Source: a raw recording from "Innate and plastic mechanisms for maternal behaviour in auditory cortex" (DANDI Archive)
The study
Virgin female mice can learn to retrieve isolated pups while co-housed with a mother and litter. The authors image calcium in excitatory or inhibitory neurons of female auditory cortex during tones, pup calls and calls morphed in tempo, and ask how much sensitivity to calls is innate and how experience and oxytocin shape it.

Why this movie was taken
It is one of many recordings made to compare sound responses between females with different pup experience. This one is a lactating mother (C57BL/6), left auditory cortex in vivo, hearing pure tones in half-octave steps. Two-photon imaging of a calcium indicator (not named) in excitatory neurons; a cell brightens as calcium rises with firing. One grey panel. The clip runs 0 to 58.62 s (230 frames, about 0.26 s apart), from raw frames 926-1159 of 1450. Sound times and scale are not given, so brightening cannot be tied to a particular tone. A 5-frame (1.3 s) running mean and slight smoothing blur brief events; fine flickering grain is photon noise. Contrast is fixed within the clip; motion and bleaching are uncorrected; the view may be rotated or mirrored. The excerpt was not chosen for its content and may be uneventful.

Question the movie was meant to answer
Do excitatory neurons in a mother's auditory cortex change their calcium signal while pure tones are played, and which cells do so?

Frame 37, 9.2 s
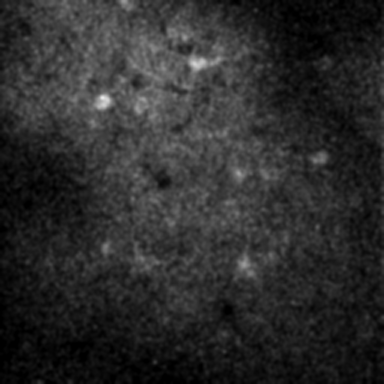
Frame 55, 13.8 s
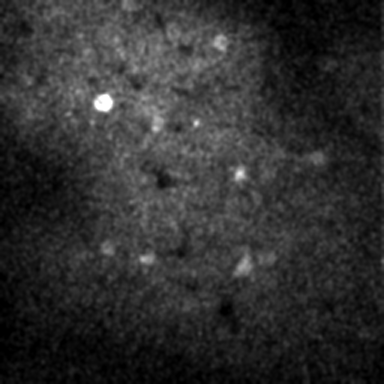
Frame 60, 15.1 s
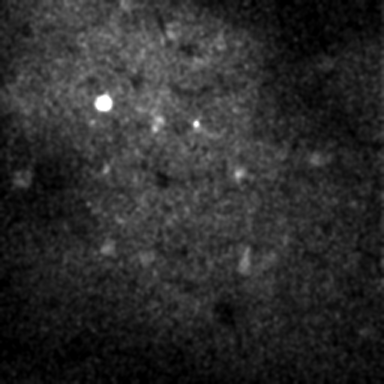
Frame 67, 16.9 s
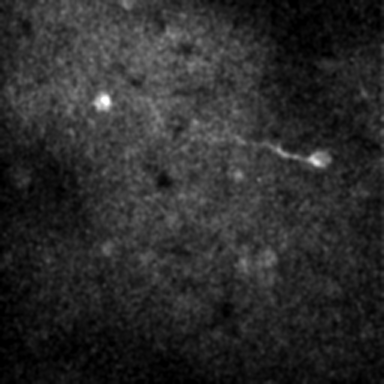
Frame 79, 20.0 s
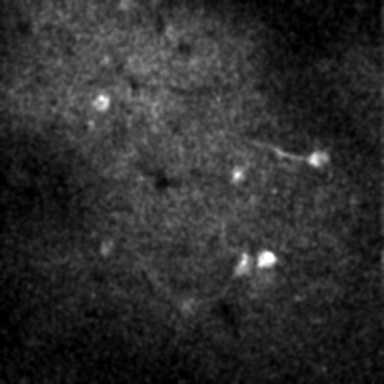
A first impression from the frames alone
Possible distal-first activation: the compact spot and a faint process beside it light up about 2-3 s before the aligned neuron bursts. Frames: at 14.8-15.1 s the compact spot is intense, and a thin strand leaves it along the course later occupied by the far part of the long dendrite. The soma is still near baseline. It climbs from 16.4 s and peaks near 17.7 s, with the dendrite brightest at 17.9 s, while the spot is already fading. Note 5 took the opposite time courses as evidence against one cell, but an active distal branch before a somatic burst would give the same order. The spot is also bright at 0, about 6 and 35-36 s, with a faint haze beside it near 36 s and no somatic burst, which could be distal events that failed to recruit the soma. Established: cortical dendrites can generate local calcium events. Inference: spot and dendrite belong to one cell. A delay of 2 s or more is long for simple dendrite-to-soma coupling, so separate cells remain quite possible.

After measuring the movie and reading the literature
Bright spot leads one neuron's burst only once
A bright spot flashes about three seconds before a neuron whose long branch points toward it, but this happens after only one of four spot flashes and the spot stays dark when the neuron fires, so they are more likely separate cells, although a faint strand from the spot briefly reaches the branch's path.

Pyramidal cells can generate calcium events in their dendrites before the soma fires. The first reader asked whether a compact spot and a strand beside it are the far end of a neuron that bursts 2-3 s later. Two limits come first: without a z-stack the identity of spot and dendrite cannot be decided, and the clip holds a single burst.

The sequence is real, once. Spot half-rise is 13.8 s and soma half-rise 16.9 s; undoing the five-frame average leaves about 2.8 s. Drift is about a pixel and saturation negligible. The strand is probably real: 0.2% of random placements match it.

Does it belong to the neuron? One measurement goes the reader's way. In the averaged movie the stretch between strand and dendrite looked silent, but in two deconvolved frames it is lit at 4.0 sd, reaching (243,142), a place the dendrite occupies during the burst. A junction and a crossing would look alike. That stretch also half-rises about 0.4 s before the soma in the averaged movie, though not convincingly after deconvolution, and a faint twig appears to lead by 0.8-1 s. Dendritic signal declines away from the soma, so a dark distal spot is not decisive.

More speaks the other way. Of four spot events, three have no burst after them; their somatic signals lie within the quiet range. One in four is unremarkable, since 14% of the clip falls in the relevant window. In the one burst the spot shows +1.3 sd and the strand none. The dendrite's far end also follows another line, dark during the spot event. Most of the visible dendrite rises with the soma, within 0.11 s. In two other neurons here three measurable process regions rise after their somata, and a fourth was unusable. In two other movies, showing a different field, five events from two process-soma pairs rise within 0.18 s.

I therefore favour two separate structures, at about 80%, and give one cell about 12%. Why each became active is untested: sound times are absent and a tone rhythm was only marginal. A profile that lit in the same frame as the spot did so in only one of four events, so it is no stable partner either.

Even the one-cell reading would be a known kind of event. Simultaneous soma-dendrite imaging finds independent dendritic events rare, and dendritically initiated events preceding increased activity are described in hippocampal CA3. The source paper could not be opened; the record does not mention dendrites. The full unsmoothed recording and a z-stack would decide. I score it low.

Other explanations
(a) Same cell, distal event before the somatic burst: about 12%. For: alignment, order, strand reaching the dendrite's path. Against: 1 of 4 events, dark spot and strand in the burst, nothing between (243,142) and the soma in the spot event, long lag.
(b) The spot cell drives the neuron by a synapse: under 2%; multi-second delay.
(c) Both driven by sounds at different times: compatible with two structures, untested because sound times are absent. Best onset period 3.46 s is marginal (R 0.37 against null 0.34 here; 0.34 against 0.31 in the other tone clip), 4.2 s equally good here. Another profile at (157,122) switches on in the same frame as the spot, but in only 1 of 4 spot events, so it shows no stable partnership.
(d) Processing artefact: the 2.8 s lag is not from averaging or drift. The strand and its last stretch could be grain (about 15%) since they depend on few frames; deconvolution adds noise; the excerpt limits the test to one burst.
(e) Distal twig (223,124)-(236,140) joining the dendrite brightens about 15.9-16.1 s, before the soma: 3.5 sd in one deconvolved frame; 4-frame mean 115 against a quiet maximum of 66 there, exceeded by 1% of random placements. Post hoc, 1 event: about 25% real.

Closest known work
Nearest opened: PMC6821494 (passages): soma and contiguous dendrite imaged together in mouse motor cortex at about 15 Hz. Most dendritic transients coincide with global events; independent ones are rare, and rarer in L2/3 dendrites than in L5 tufts; sustained branch activity lasting up to seconds mostly follows global events. Same: question and method type. Differs: identity of soma and dendrite established, other area.
PMC13475495 (opened, passages): hippocampal CA3; dendritically initiated calcium events often precede a rise in the neuron's activity. Closest to the proposed reading; other region, identity established.
PMC6974354 (opened, passages): V1 L5; branch-specific events rare and hard to separate with GCaMP6s.
PMC9233502 (opened, passages): auditory cortex L2/3 dendrites under anaesthesia, traced to their soma by z-stack, the step missing here.
PMC7459331 (opened, passages): sparse bursting L2/3 auditory neurons; only background.
PMC6664352 (not opened; abstract): review of soma, axon and dendrite calcium signals.
Left as new: nothing established; at most one unverified event in a mother's auditory cortex.

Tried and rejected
My own first claim of a silent gap between strand and dendrite: true of the 5-frame mean, false of deconvolved frames 57-58; withdrawn. My first claim that (157,122) is a better partner for the spot: true in 1 of 4 events only; withdrawn. Dendrite-soma controls in this clip: 3 process regions in two other neurons rose 0.2-0.55 s after the soma, but a fourth region, (141,237), gave no usable rise (amplitude 32), so this control is partial. Arch path as a link: not above noise. Spot-soma lag correlation: within null. Bulk lag correlation in the other movies gave 1-3 frames of dendrite lead; half-rises differ by at most 0.18 s, so I infer slower somatic decay. Onset-time folding for tone times: marginal, unused.

